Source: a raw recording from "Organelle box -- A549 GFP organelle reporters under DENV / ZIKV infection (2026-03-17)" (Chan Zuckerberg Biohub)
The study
Live A549 human lung adenocarcinoma cells, each well carrying one GFP-tagged organelle marker, were imaged in 3D every 6 h on a spinning-disk confocal, either uninfected or infected with dengue or Zika virus. The collection allows organelles and cell shape to be followed over time with and without infection.

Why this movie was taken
It is one field of the uninfected control, well A2, one of two control fields with this marker; the others are dengue (well C2) and Zika (well D2). Left panel: GFP-tagged H2BC21, a chromatin marker, as a maximum projection that may not span the cells' whole depth, gamma 0.7; the brightest parts can saturate. Right panel: label-free phase of the same field, one plane, reconstructed from brightfield. 0.353 µm per pixel in the caption; fluorescence is reduced in size. Five frames, at 0, 6, 12, 18 and 24 h after the first frame; no virus was added to this well. Frames with no cells in focus are black; the caption gives "2", which may be a count or a frame number. Cells can move, divide or detach unseen between frames. Bleaching, drift and focus are not corrected.

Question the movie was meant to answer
Without virus, what do the number, position, shape and chromatin appearance of the nuclei, and the cells in phase, do over 24 h?

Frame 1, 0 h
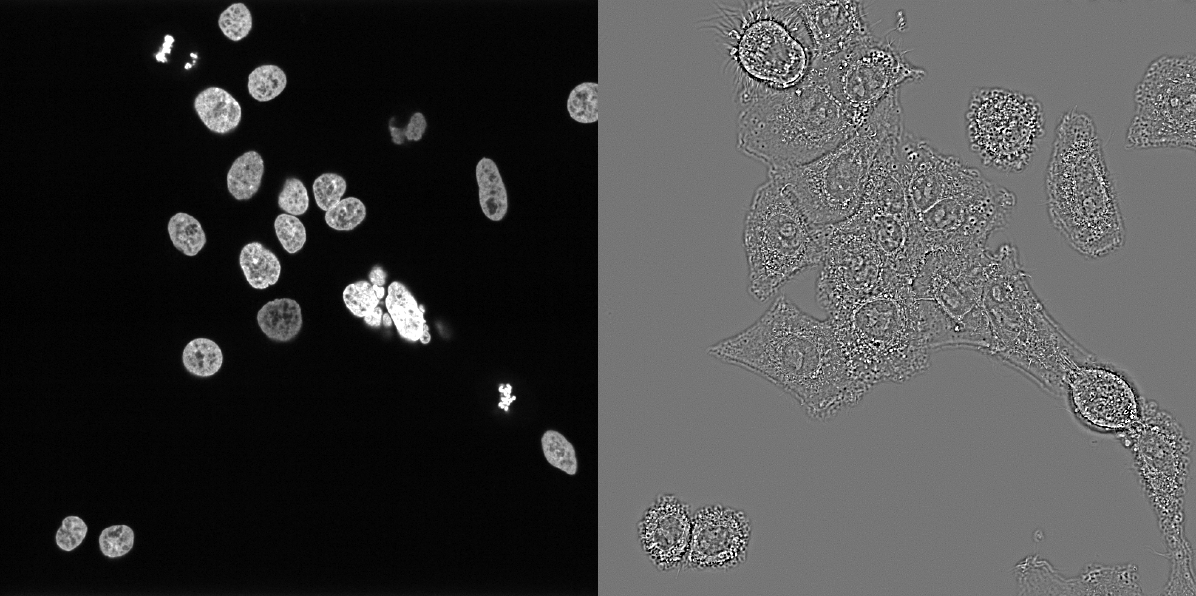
A549 cells are epithelial-like lung adenocarcinoma cells that spread, crawl, form loose islands and divide about once a day or faster (control A549 cultures have doubled in 19 h, PMC6039982). Here H2BC21-GFP is built into nucleosomes, so its signal follows DNA packing as well as how much tagged histone each cell expresses; phase shows the cell bodies. This uninfected field sets the baseline of division, movement and spontaneous nuclear damage against which dengue and Zika effects can be judged.

The population is subconfluent, covering a little under half the field, and some of it is dividing. Most cells are in interphase, with smooth oval nuclei, textured chromatin and dark holes that are probably nucleoli, inside flat cells joined in an island. Two cells are in mitosis: their chromatin is compacted into intense clumps and their bodies have rounded up, one still held by retraction fibres. The upper one has a compact bar of chromosomes with two small clumps lying well off it. Anaphase would give two matching masses, so this is better read as a metaphase plate with chromosomes that have not congressed; the lower cell resembles prometaphase. A touching pair of small cells away from the island may be recent daughters.

Not every nucleus is normal. Two very bright nuclei are surrounded by lobes and micronuclei, yet lie where phase shows spread cells, so earlier chromosome missegregation fits better than apoptosis. An isolated, granular round cell has a dim, broken-looking nucleus; it may be dying, or partly outside the projected depth.

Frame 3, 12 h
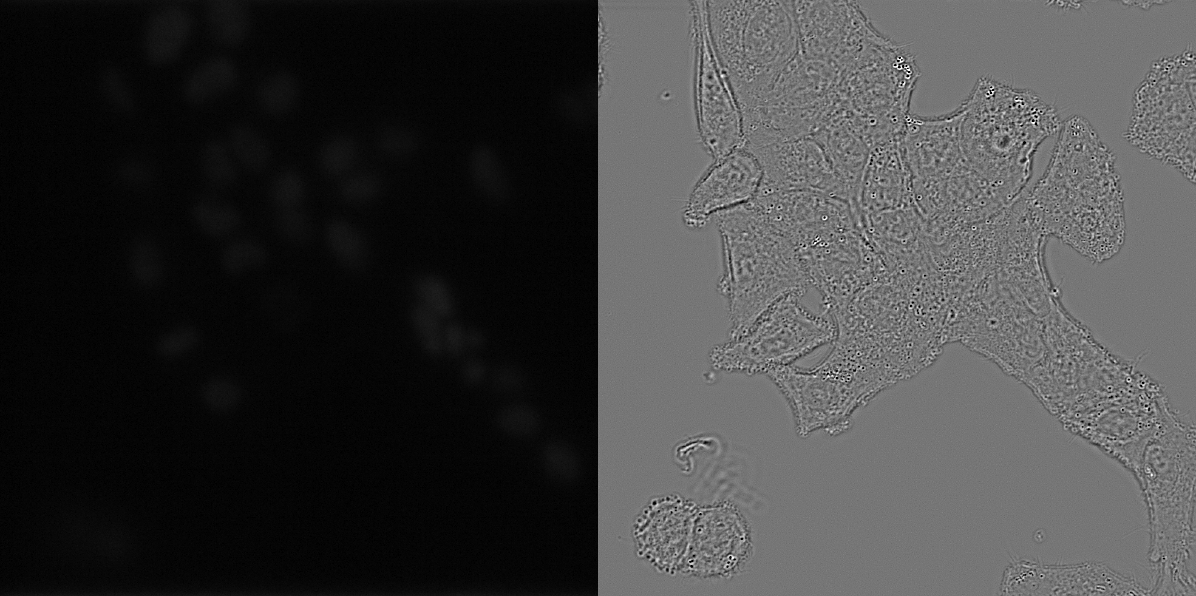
The island is growing denser and more continuous as cells finish mitosis, respread and move together; they now cover about 55% of the field, up from about 45%. Both rounded mitotic cells have gone. Where the lower one stood, two ordinary nuclei lie side by side among flat cells, so it probably divided; for the upper one, flat cells and ordinary nuclei occupy its place but no pair of daughters can be picked out. No clearly mitotic rounded cell stands out in phase and no condensed chromosomes stand out in GFP. The cells still crawl: two narrow cells, each with its own nucleus, lie along the island's edge, and small gaps remain between neighbours.

The isolated granular cell has probably spread and joined the island, since a flat cell with a single nucleus lies in its place; that weakens my suggestion that it was dying. The separate pair stays rounded and touching, still two cells, so if they are daughters they have respread unusually slowly, perhaps from poor attachment or stress.

H2BC21-GFP is dim and blurred in every nucleus, as expected when the imaged depth misses the nuclei, so this is not evidence of chromatin loss. The nuclei can still be counted, at about 30 against 22 at the start, and the dim nucleus in the island is still single. The two brightest nuclei have moved with their cells toward the island's arm, and at least three small bodies lie beside them, so the abnormal nuclei and probably their micronuclei persist in living, attached cells.

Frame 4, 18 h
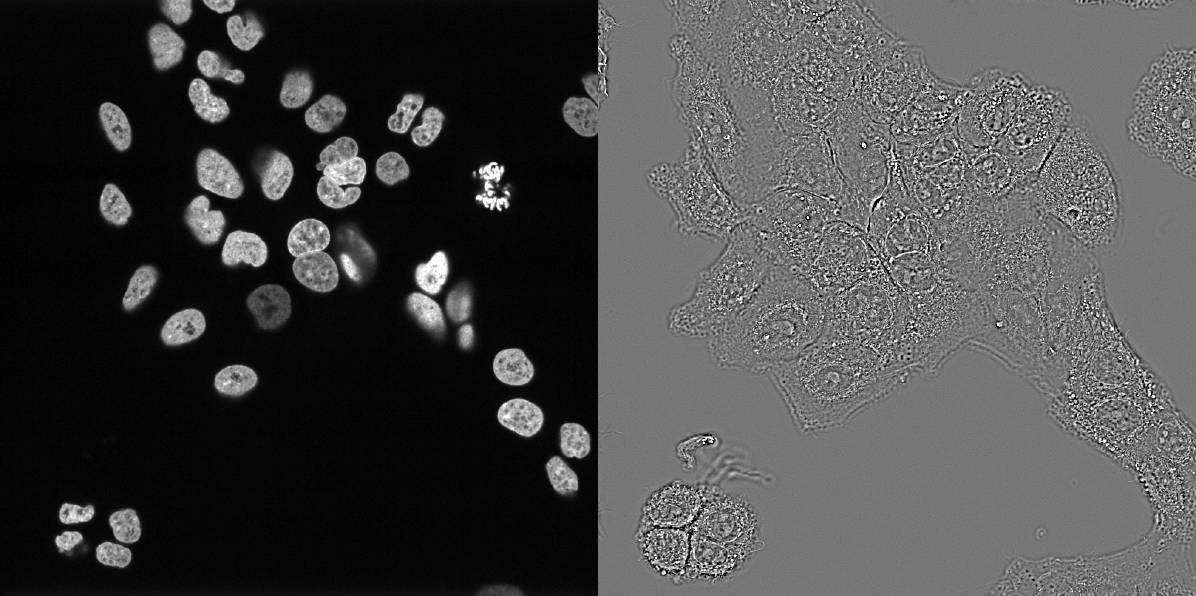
The culture is dividing strongly, with about 43 nuclei or mitotic figures against about 30 at 12 h. The isolated pair has become a compact cluster of four cells with four nuclei, so both cells probably divided within 6 h, as near-synchronous sisters would. This corrects my suggestion that they were slow to respread from stress: they cycle, but stay rounded together, perhaps because they grip each other better than the substrate. Two of the four nuclei are clearly smaller, so that division may be the more recent. In the island, six nuclei now occupy the area where a neighbouring group of three lay, most simply explained by each dividing.

At the island's right edge, a cell that had one oval nucleus at 12 h now has condensed chromosomes in two ragged groups with stragglers between and outside them. Arms point in many directions and the groups do not match, so faulty or early prometaphase fits better than a normal anaphase, although the cell has hardly rounded up.

The narrow edge cells have spread and gaps have closed, making the sheet more continuous. Back in focus, H2BC21-GFP shows textured interphase chromatin with probable nucleoli, confirming that the 12 h dimness was not chromatin loss. Nuclear abnormality has changed as well as persisted. A tight cluster of lobed, notched nuclei lies where smooth oval nuclei stood before, so its odd shape is new and probably follows the recent divisions. The bright pair, by contrast, is smoother, with a small separate nucleus nearby and few of its earlier satellites visible. All these nuclei lie in attached cells, which favours division errors or crowding over apoptosis.

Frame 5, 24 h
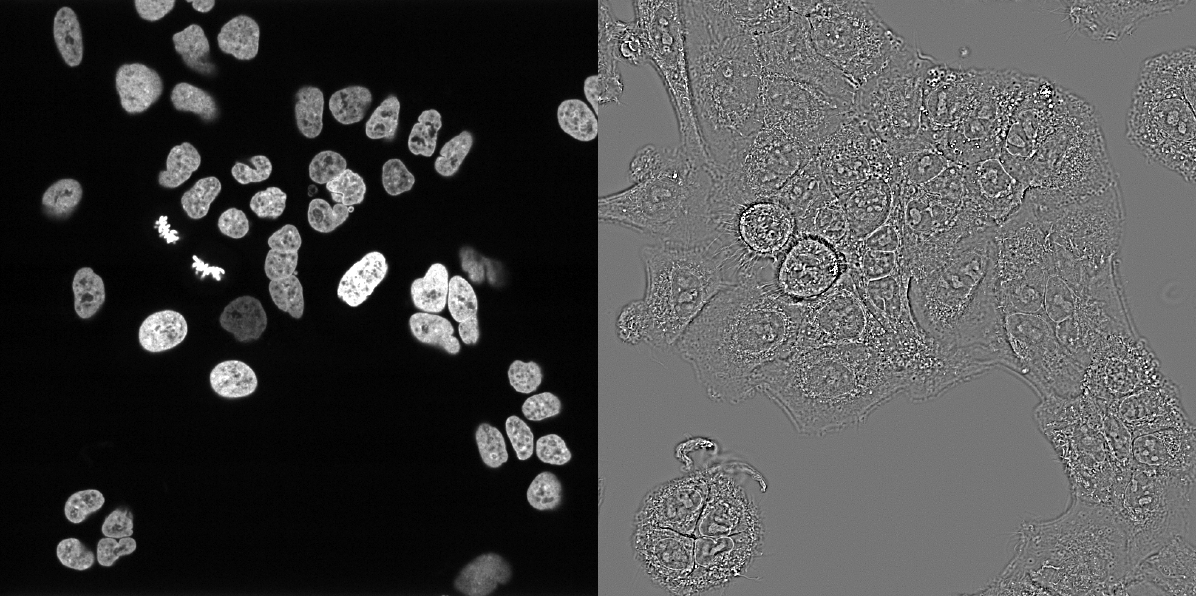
The sheet is still proliferating. Two touching cells inside the island have rounded up, and each holds one compact H2BC21 plate with ragged chromosome arms, so these are two late-prometaphase or metaphase cells rather than one cell in telophase. Two large, indented nuclei lay side by side nearby at 18 h and are their likeliest precursors. Their timing would suit sisters, but their lineage is unseen. Next to them, four large nuclei averaging about 200 µm² have been replaced by about eight averaging 130 µm², the size change expected of fresh daughters. The lower-right arm holds six nuclei where there were four, and its two largest have given way to smaller ones; division is again the likeliest source, though migration could contribute.

Other cells look as if they are preparing to divide. Two nuclei at the island's lower edge are about a third larger and roughly twice as bright in total, while the dim nucleus close by is unchanged. This fits passage through S phase toward G2, though focus may add to it.

The edge cell's scattered chromosomes are gone. A blurred, two-lobed nucleus or pair of nuclei lies farther down that margin, but I can't tell whether it came from this cell or whether the cell divided, slipped out of mitosis or was lost. The four-cell cluster stays at four and its nuclei have grown, consistent with interphase after its recent divisions.

The lobed cluster that appeared by 18 h keeps its notches, with small ring-like bodies beside it, so attached cells tolerate such nuclei for hours without virus. The dim nucleus persists near bright ones, probably reflecting unequal tagged-histone expression.

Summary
These uninfected A549 cells form an adherent, proliferating population: interphase cells spread and crawl within an island, round up to divide, then respread. H2BC21-GFP reports chromatin packing, but also each cell's tagged-histone expression.

I count about 22 nuclei or mitotic figures at 0 h, 30 at 12 h, 43 at 18 h and 50 at 24 h, while the area covered by cells rises from about 45% to 72% of the field. At 0 h two cells were in mitosis, one with chromosomes off its plate. By 12 h both were gone; two nuclei lay where the lower one stood, so it probably divided. The isolated pair became four cells between 12 and 18 h, the clearest division evidence, and a nearby group of three island nuclei became six. At 18 h an edge cell held scattered chromosomes while nearly flat. By 24 h about eight smaller nuclei had replaced four large ones in the island's centre, and two touching cells were in late prometaphase or metaphase. Division must account for much of this rise, which would fit the 19 h doubling reported for control A549 cells (PMC6039982); entry from outside the field, and lobes counted as nuclei, add an unknown share.

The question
Partly answered. Without virus, nuclei slightly more than doubled in number, shifted as cells crawled and divided, and mostly stayed oval with textured chromatin. Lobed or fragmented nuclei were a minority at 0, 18 and 24 h, but not always the same ones: the bright, micronucleated pair of 0 h became smoother by 18 h, while a new lobed cluster appeared between 12 and 18 h where smooth oval nuclei had been. Phase shows the island becoming denser and more continuous, with rounded mitotic cells at 0 and 24 h. No widespread cell death is visible.

The 12 h chromatin frame is out of focus and usable only for counts and rough position; 6 h is blank. Gaps of 6 to 12 h hide most divisions, deaths and migration, so lineages and rates can't be measured. A second field of the same well also fills in, divides and contains lobed and budded nuclei, but two fields of one well can't define normal variation between wells.

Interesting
1. The isolated cells divided in the same 6 h window, and the two metaphases at 24 h touch. Sisters may inherit similar cell-cycle timing; cycle lengths of related cells are correlated in human cancer cell lineages (PMC7018508). The first case is fairly convincing, the second only suggestive, and chance remains possible. Imaging every 10 min with lineage tracking, compared against randomly paired cells, would test this.

2. The flat edge cell with scattered chromosomes at 18 h may have failed to round up or align them, and could have become tetraploid or aneuploid. Cells prevented from rounding do suffer spindle defects (PMC7423972), but here it could simply have been caught early in mitosis. I am confident of the disordered chromosomes, but not of the outcome. Live imaging with tubulin and membrane markers, then chromosome counting, would show it.

3. A dim, apparently single nucleus stays in nearly the same place at 0, 12, 18 and 24 h with no equally dim neighbour, so it may not have divided. Dimness alone does not mean arrest: in the second uninfected field, two dim nuclei were each replaced by two dim nuclei by 12 h, as expected if low tagged-histone expression is inherited. So this could be a slow or arrested cell that also expresses little tag; this is tentative, since identity was not tracked. DNA dye would separate low DNA from low tagged histone, and a FUCCI reporter or EdU labelling would test cycling.

